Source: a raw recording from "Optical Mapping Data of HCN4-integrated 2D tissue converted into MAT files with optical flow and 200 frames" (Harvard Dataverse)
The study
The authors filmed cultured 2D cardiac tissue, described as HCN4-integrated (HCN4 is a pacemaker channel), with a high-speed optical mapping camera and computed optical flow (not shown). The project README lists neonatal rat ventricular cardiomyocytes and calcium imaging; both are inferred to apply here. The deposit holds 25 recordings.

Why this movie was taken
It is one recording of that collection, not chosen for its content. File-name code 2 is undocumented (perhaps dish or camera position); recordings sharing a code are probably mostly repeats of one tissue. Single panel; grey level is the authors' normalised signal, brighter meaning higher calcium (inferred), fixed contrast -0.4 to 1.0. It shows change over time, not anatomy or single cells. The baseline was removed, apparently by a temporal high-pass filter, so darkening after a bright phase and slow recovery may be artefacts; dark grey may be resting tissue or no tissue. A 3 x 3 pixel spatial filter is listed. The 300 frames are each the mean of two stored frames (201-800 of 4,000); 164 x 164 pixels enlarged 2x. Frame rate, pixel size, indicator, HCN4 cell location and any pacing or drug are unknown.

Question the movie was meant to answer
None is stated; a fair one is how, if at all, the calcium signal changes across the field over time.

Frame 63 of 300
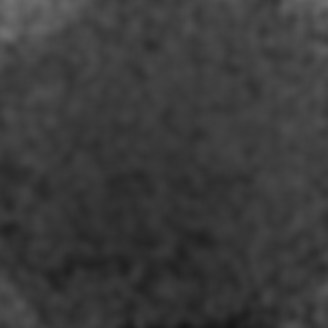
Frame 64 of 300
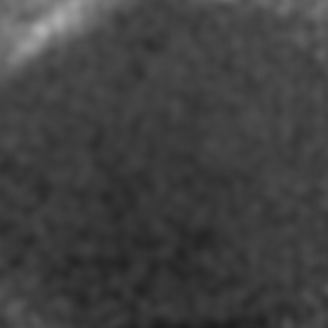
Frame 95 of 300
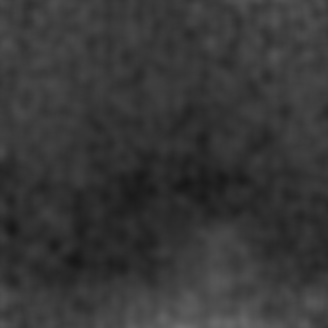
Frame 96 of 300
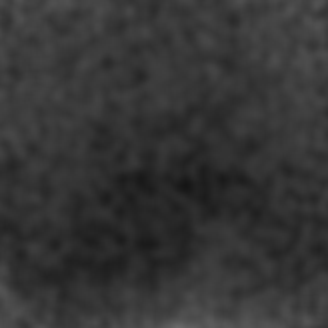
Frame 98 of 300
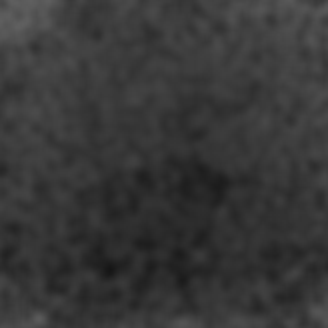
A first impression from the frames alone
Two rhythms share one sheet and the faster takes it over. Seen: the leading flank fires every 36 frames while the other flank fires at 42, then about 40, then 36. The meeting apex of the two arms moves toward the slower flank (frames 69/77, 112/120, 146/154) until one oblique wave with a short bend remains (185 onward). Established: in coupled myocytes a faster source excites a slower one before it reaches threshold. Inference: two sources at or beyond the border, the slower one captured. The intermediate 40-frame interval may be the capture beat itself. One wave with a lengthening detour remains possible, but fits poorly with the slower side having led at frame 23.

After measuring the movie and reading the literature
A faster beat takes over heart-cell sheet
In one recording of cultured heart cells, waves from the upper left arrived faster than waves from the upper right, so their meeting line swept right until, on the fourth full beat, the left wave drove the whole view at one rate.

What fires at each entry is not visible: both origins lie beyond the field, and pacing and HCN4 cell positions are unknown. What follows concerns one takeover in one of four recordings.

The sheet is crossed by calcium waves from above. At first two arms meet in a peak; later one slanting wave crosses from the upper left. The left flank fires every 36 frames throughout, while the right fires at 42.6, 42.7, about 40 and then 36. The boundary between the two intervals is sharp and moves right, and the peak moves with it, from column 58 to 96 to 138 in one row, before reaching the margin. Both intervals occur in the same frames, so splicing, pair averaging or filtering is a poor explanation.

Is this capture? I took the two intervals between beats 1 and 2, with one template for each wave, and forecast the next beats by letting the earlier wave win at every pixel. Beat 3 was forecast to 0.42 frame and beat 4 to 0.35. The forecast has the right wave still reaching its own edge on beat 3 and the left wave getting there first on beat 4, as seen. Beat 4 was early against the right side's own schedule in 54 of 54 edge rows. The 40-frame interval therefore fits the capture beat. The lag of right behind left rises in equal steps and then stops, a better fit than gradual saturation.

Several measurements weaken the reader's fuller story. The slow rhythm was not a standing one: the preceding interval was about 50 frames everywhere, with both flanks changing at the same beat. The second period is known from two cycles. Conduction slowed by about 15% on the right flank over beats 1 to 3, so some lengthening delay is real, though it supplies about 2 of the 13 frames needed. The forecast peak on beat 3 is 10-14 pixels off in the lower rows. And the small bend left at the right margin is not a trace of the slow source, since 3 of 3 other recordings show it at slower rates.

So two separate entries with capture is the likeliest account, about 75%; two steady pacemakers is only one version. Re-entry or pacing at the left would look the same, and one upstream wave with a hidden slow path is not excluded.

None of the three other recordings, probably the same tissue, shows a moving meeting line. The record reports nothing on rhythm. The nearest paper opened, PMC4452796, already reports driving sites changing in rat cardiomyocyte sheets, and capture by a faster source is textbook. What remains is a well-timed example of a known event.

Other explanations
1. One upstream wave with a right-hand path whose delay lengthens until the left wave gets there first. For: both flanks shared the ~50-frame interval and changed at the same beat; the right flank slowed about 15% over beats 1-3. Against: equal increments of 6.4-6.9 frames on two beats, then a ceiling at the ordinary left-to-right crossing; the right led by 4 frames at beat 1 and trailed by 9-10 at beat 3, so a hidden path would need about 13 added frames while the visible right path added about 2. A hidden path outside the field cannot be excluded. About 20%.

2. The fast left source is re-entry or a triggered burst, not automaticity. For: abrupt change from about 50 to 36, very regular after. Against: no circuit in view; same left-led route at 58-60 frames in 3 of 3 other recordings. Compatible with capture; untested.

3. External pacing at the left from beat 2. For: regular intervals. Against: the same geometry holds with drifting intervals (58.4-59.2) in 1218. Not excluded; no pacing record. Also compatible with capture.

4. Splicing, averaging or filtering artefact. Two intervals in the same frames with a sharp moving boundary speak against it. About 1%. The ~50-frame interval is the one value filtering could bias, since it comes from decays.

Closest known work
Nearest opened: PMC4452796 (passages). Neonatal rat cardiomyocyte monolayers with calcium mapping; 1.3 activation sites per dish on glass, 2.8 on PDMS, different sites taking turns to drive the sheet. Same: cell type (inferred here), method and change of driving site. Differs: passages read map the first beat of each site, not a collision line moving beat by beat, and have no HCN4 tissue. What is left as new is only a beat-by-beat record of one handover in this deposit.

PMC7770336 (passages): two competing pacemaker regions in rat and human right atrium, the lead jumping between them with rate. Differs: intact atrium, rate changed by drugs.

PMC5644204 (passages): rat myocyte co-cultures, faster spontaneous activity and earliest activation at array margins. No collision or capture in the passages read.

PMC9408910 (passages): rat myocytes turned pacemaker-like; nothing on competing waves in the passages read.

Not opened, openings only: PMC5877903, model of pacemaker cells in monolayers; PMC12900431 and PMC13134431, phase resetting and mutual entrainment of cardiac oscillators.

Capture of a slower source by a faster one (overdrive), with a moving collision line, is established knowledge.

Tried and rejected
- Exponential (gradual delay) fit: 2.5-4 times worse than linear-then-ceiling.
- Frame repeats: none.
- Bend as a remnant of the slow source: rejected, present in 3 of 3 other recordings.
- A steady 42.5-frame right rhythm before the excerpt: rejected, preceding interval about 50.
- My first statement that conduction slowed only a few percent: wrong. It slowed about 15% on the right flank over beats 1-3.
- My first fitted two-wave model (error 0.15 frame, four parameters per beat) was not a prediction; replaced by the forecast in a check, error 0.35-0.42.
- Release or recurrence of the slow side: not testable, remaining stored frames not available.

